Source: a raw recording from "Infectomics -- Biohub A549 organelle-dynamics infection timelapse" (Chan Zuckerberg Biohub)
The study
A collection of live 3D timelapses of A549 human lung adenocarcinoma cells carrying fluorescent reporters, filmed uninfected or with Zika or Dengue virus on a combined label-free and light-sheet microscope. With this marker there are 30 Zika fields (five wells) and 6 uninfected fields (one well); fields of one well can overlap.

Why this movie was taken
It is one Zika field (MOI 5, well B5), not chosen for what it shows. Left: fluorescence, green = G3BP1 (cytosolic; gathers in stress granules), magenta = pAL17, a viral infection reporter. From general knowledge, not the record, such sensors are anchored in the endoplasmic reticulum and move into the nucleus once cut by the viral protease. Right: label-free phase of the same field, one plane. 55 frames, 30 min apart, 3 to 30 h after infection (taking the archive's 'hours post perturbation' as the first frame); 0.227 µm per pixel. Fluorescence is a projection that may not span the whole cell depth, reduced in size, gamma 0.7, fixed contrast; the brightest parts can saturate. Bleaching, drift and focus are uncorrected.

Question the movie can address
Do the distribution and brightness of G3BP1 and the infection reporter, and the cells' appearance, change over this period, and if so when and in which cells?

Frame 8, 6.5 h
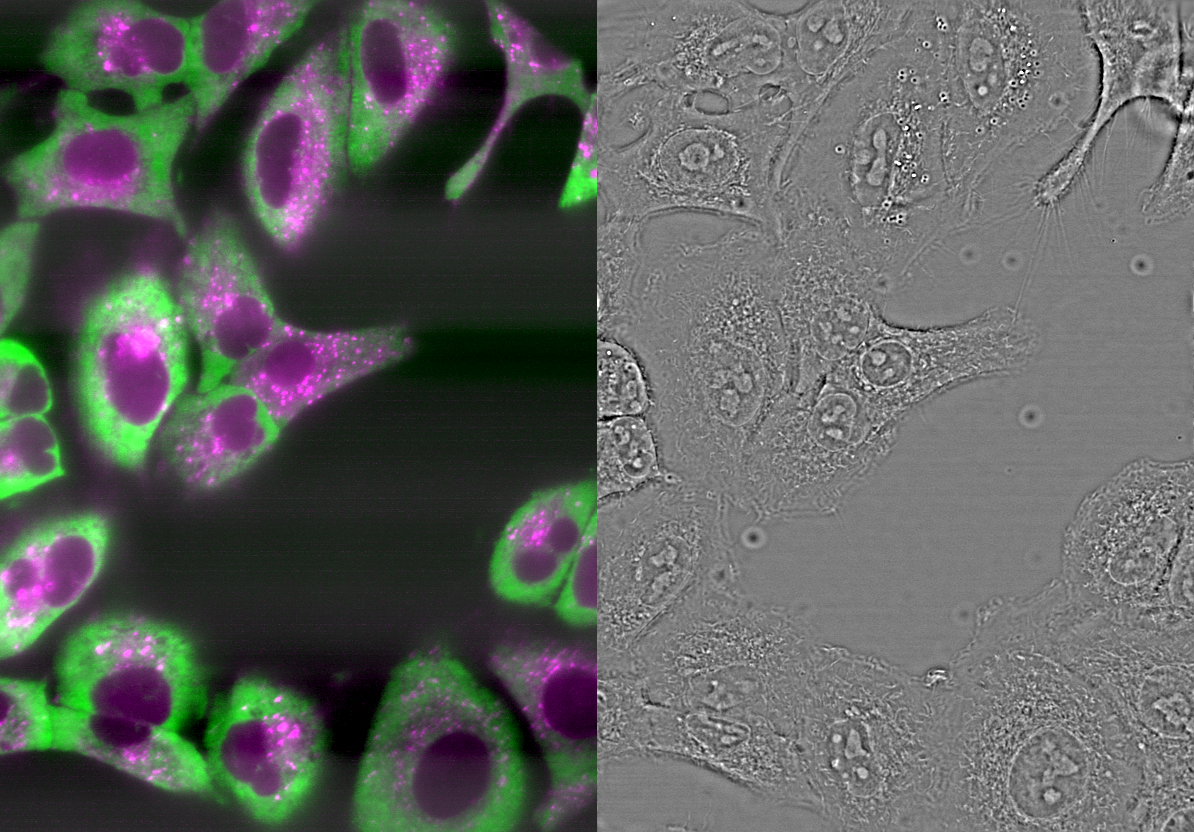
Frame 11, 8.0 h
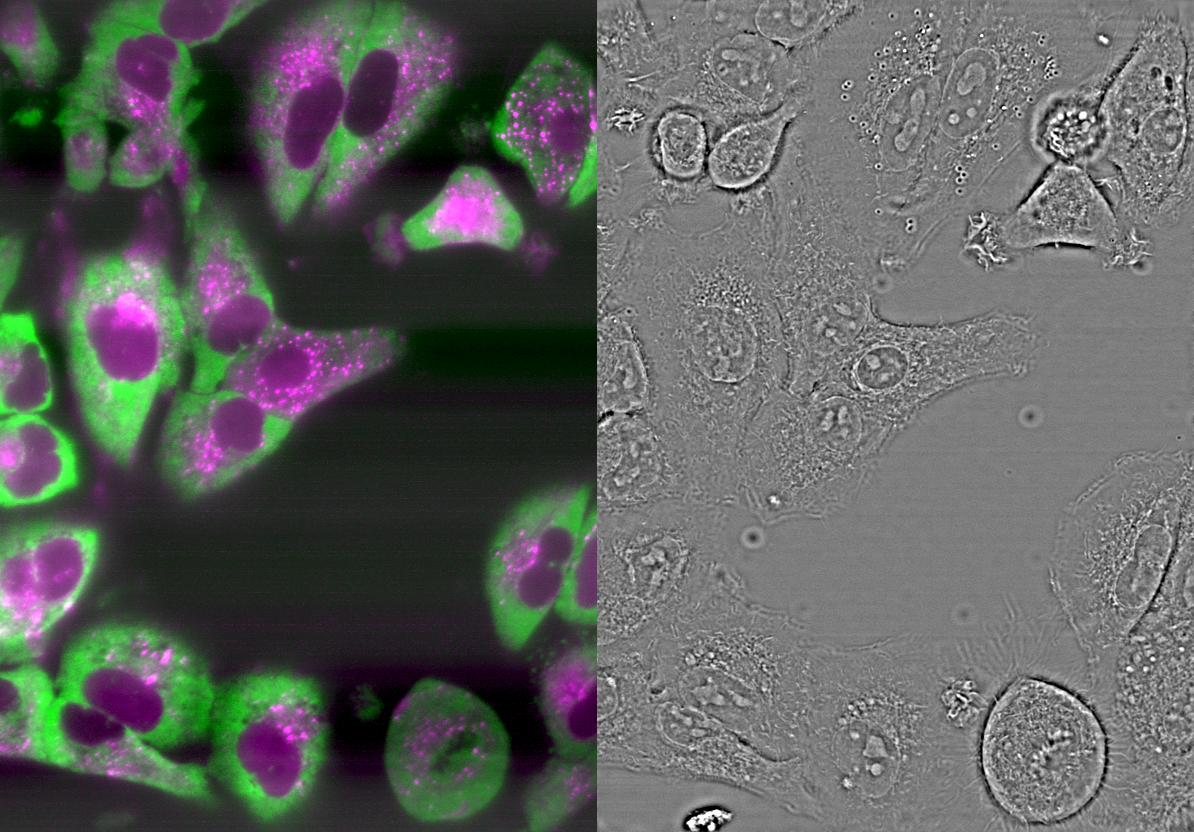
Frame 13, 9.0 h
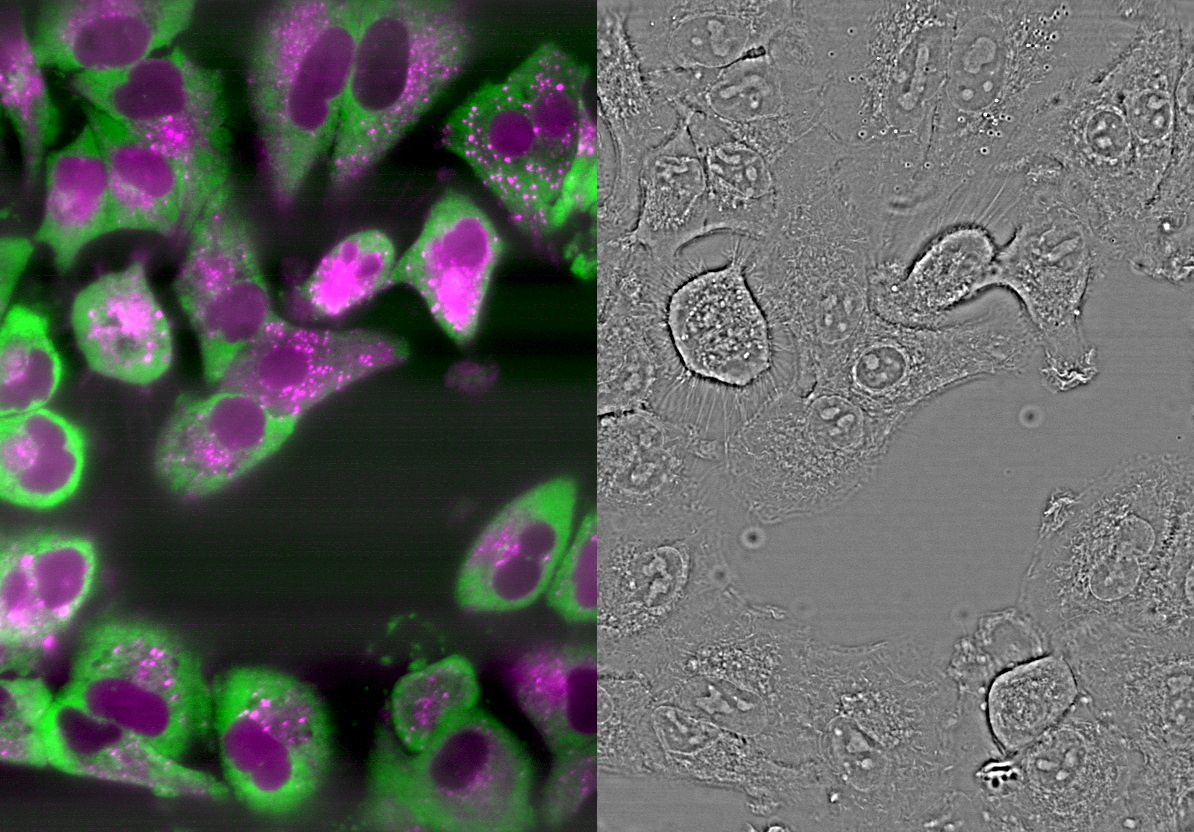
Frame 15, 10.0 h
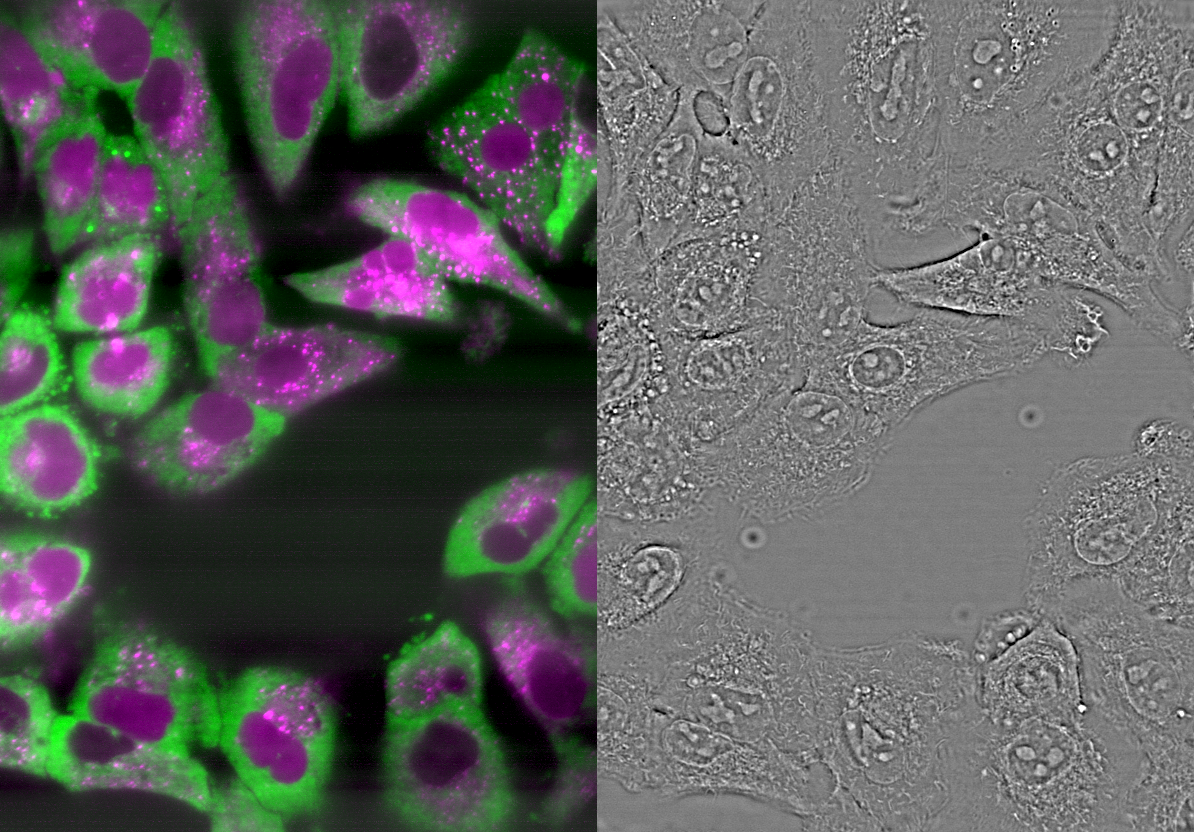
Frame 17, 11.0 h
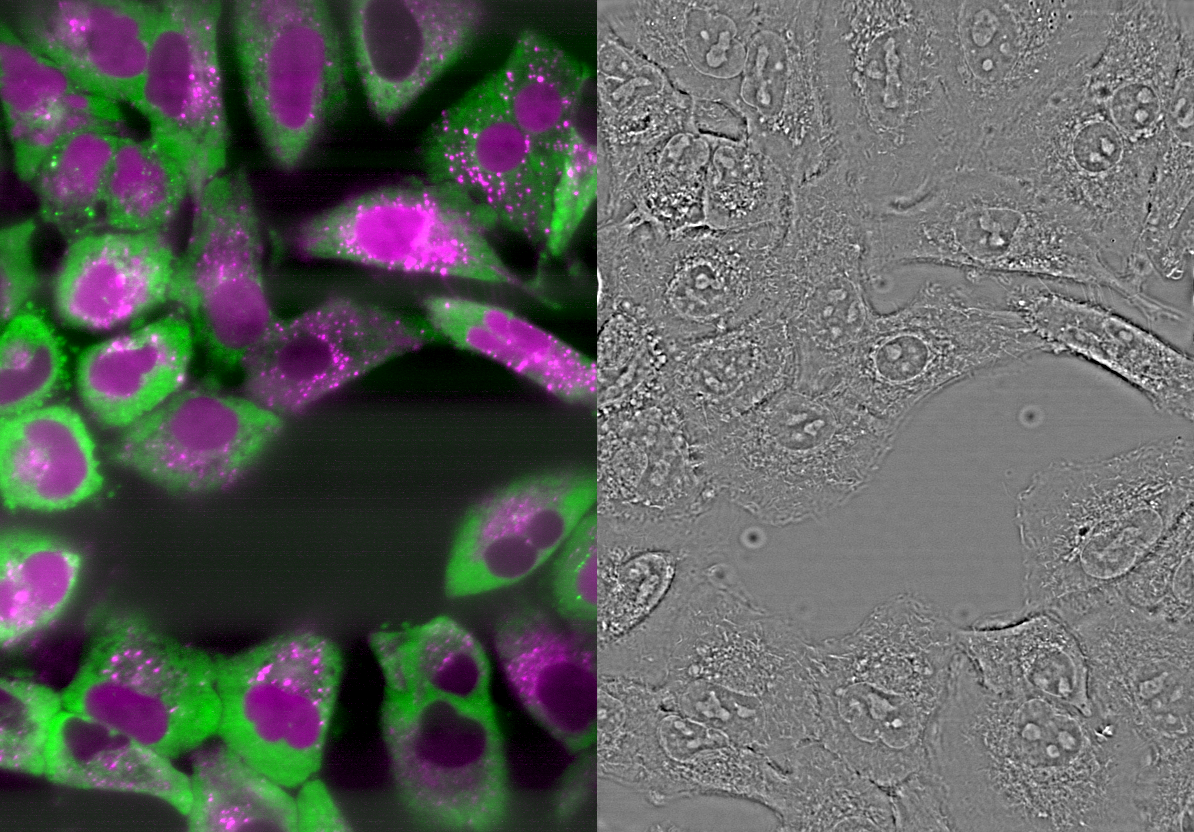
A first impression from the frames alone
Sister cells seem to share sensor state, and perhaps its timing. Frames: both upper-left and both left-hand daughters acquire bright nuclei, and later G3BP1 foci. Both lower daughters of the 8.0 h metaphase cell stay dim with smooth G3BP1, as do the daughters across the gap. Two neighbours that may be the 15.0 h sisters fill together between 20.5 and 22 h. The upper-left mother already had slightly raised nuclear sensor before dividing. Inference: infection, or competence for it, is set before division and inherited, which could produce the left/upper clustering without local spread. The vacuolated upper-left sisters died about 4.5 h apart, so death timing is less tightly shared. Weakness: few pairs, sisters are also neighbours, and not all lineages were followed without a gap.

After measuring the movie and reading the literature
Sister cells often share Zika sensor state
In films of five wells of Zika-infected lung cells, 23 of 26 pairs of newly divided sister cells agreed on whether the infection sensor was on or off at the frame scored, more than unrelated cells equally far apart, though why they agree was not tested.

The tests this claim most needs were not run: blinded lineage tracking, onset timing against neighbours, and any test of virus in mothers. Tracking was by eye and scoring frames were chosen after viewing.

Within those limits, newly divided sisters tend to share infection-sensor state. All six pairs the first reader named hold up, four on and two off. Across five Zika wells, 23 of 26 pairs agree at a control-based cut, against 15.8 expected from non-sister pairs at matched distance (p=0.0013); 22 of 26 agree at neighbouring cuts. The mean difference in log2 nuclear/cytoplasmic sensor is 0.47 for sisters and 1.01 for matched non-sisters. Raw nuclear brightness gives the same direction. In the one uninfected movie opened no nucleus filled in the frames viewed.

Several results go the other way. At cuts inside the control range the separation shrinks, for example 19 of 26 against 33 of 52 nearest-neighbour comparisons at zero. Well B6 shows almost no effect. One main-movie pair, M9, agrees early but by eye becomes one bright and one dim nucleus from about f44. Two unscored pairs differed in death, and possibly in sensor state. Matched non-sisters agree in about 61%, so place or field may contribute.

Timing is weaker. Of five pairs with measured onset, four cross the cut within 2 h; the fifth, M5, differs by 5.5 h by ratio although raw signal rises in both together. Death looks loosely aligned by eye in three pairs.

The projection may not span the cell, and sisters share height, focus and reporter level, which could make them look alike in brightness and ratio. Visible filling in the tiles argues against this as the whole cause, but it was not tested. Magenta saturates in under 1% of panel pixels in the frames checked, capping differences among the brightest nuclei.

Infection before mitosis, handed to both daughters, is the simplest reading: in 8 of 10 measured cases the mother of an on pair was below the cut before dividing. An inherited host state fits as well and better explains the off pairs. Neither cause was tested, and the claim that this explains clustering without local spread is untested.

The record has no paper. The nearest papers opened describe a dengue protease reporter and adenovirus genomes split between daughters. What remains is a sister-pair count for Zika, a new case of a familiar idea.

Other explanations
(1) Inherited host state setting susceptibility or speed, about 0.25: fits on and off pairs; cannot be separated here, since virus was present from before filming. (2) Shared neighbourhood or local spread, about 0.12: nearest non-sisters agree in only 23/52, but distance-matched ones in about 61% (15.8/26) against 51% chance from the sister positive rate; part may be the field base rate. Sisters may also stay in contact longer. Not excluded. (3) Measurement and selection, about 0.1: unblinded linking, scoring frames picked after viewing, shared cytoplasm in the ring, and sisters sharing height, focus and reporter level in a projection. Raw intensity also shows the effect but shares the last bias. (4) Everyone positive at MOI 5: rejected as the whole account, 44% of scored daughters are on.

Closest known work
Nearest opened: PMC9640912 (passages): an ER-anchored, protease-released nuclear reporter for dengue in U2OS; nuclear signal rises in single infected cells, not in mock. Same sensor principle; the passages returned show no sister analysis. PMC6146703 (passages): adenovirus genomes bind mitotic chromatin and are split equally between daughters; same idea of virus passing mitosis, but a nuclear DNA virus and genomes, not sensor outcome. PMC6299096 (not opened; opening seen): sister colon cancer cells share fate under cisplatin, not from proximity; same logic, no virus. PMC13307960 (not opened; opening): heritable innate-immune expression states; bears on rival 1. Left as new: the sister-versus-neighbour count for a Zika sensor. Eight searches of titles and abstracts were made, so absence is weak evidence.

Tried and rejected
Automatic segmentation picked up gaps and vacuoles; nuclei were instead chosen by hand from candidates. Single-frame ratios are noisy: M5 at f31 (-1.10) is a misplaced marker (tile). Left out: pairs with mothers positive by eye (B6 f20, B6 f43, C6 f20), pairs losing a cell at the edge, and unclear lineages. Unscored cases against or unclear: B6 f39 (one sister became a corpse about f47-48, the other brightens only about f52-55) and C5 f9 (one apparently died about f17-20, the other filled about f25-28). C5 f2 (both on to about f14, by eye) would favour the claim and was also unscored. Dropping M5 as a raised mother was not tested. Resampling treats pairs as independent.

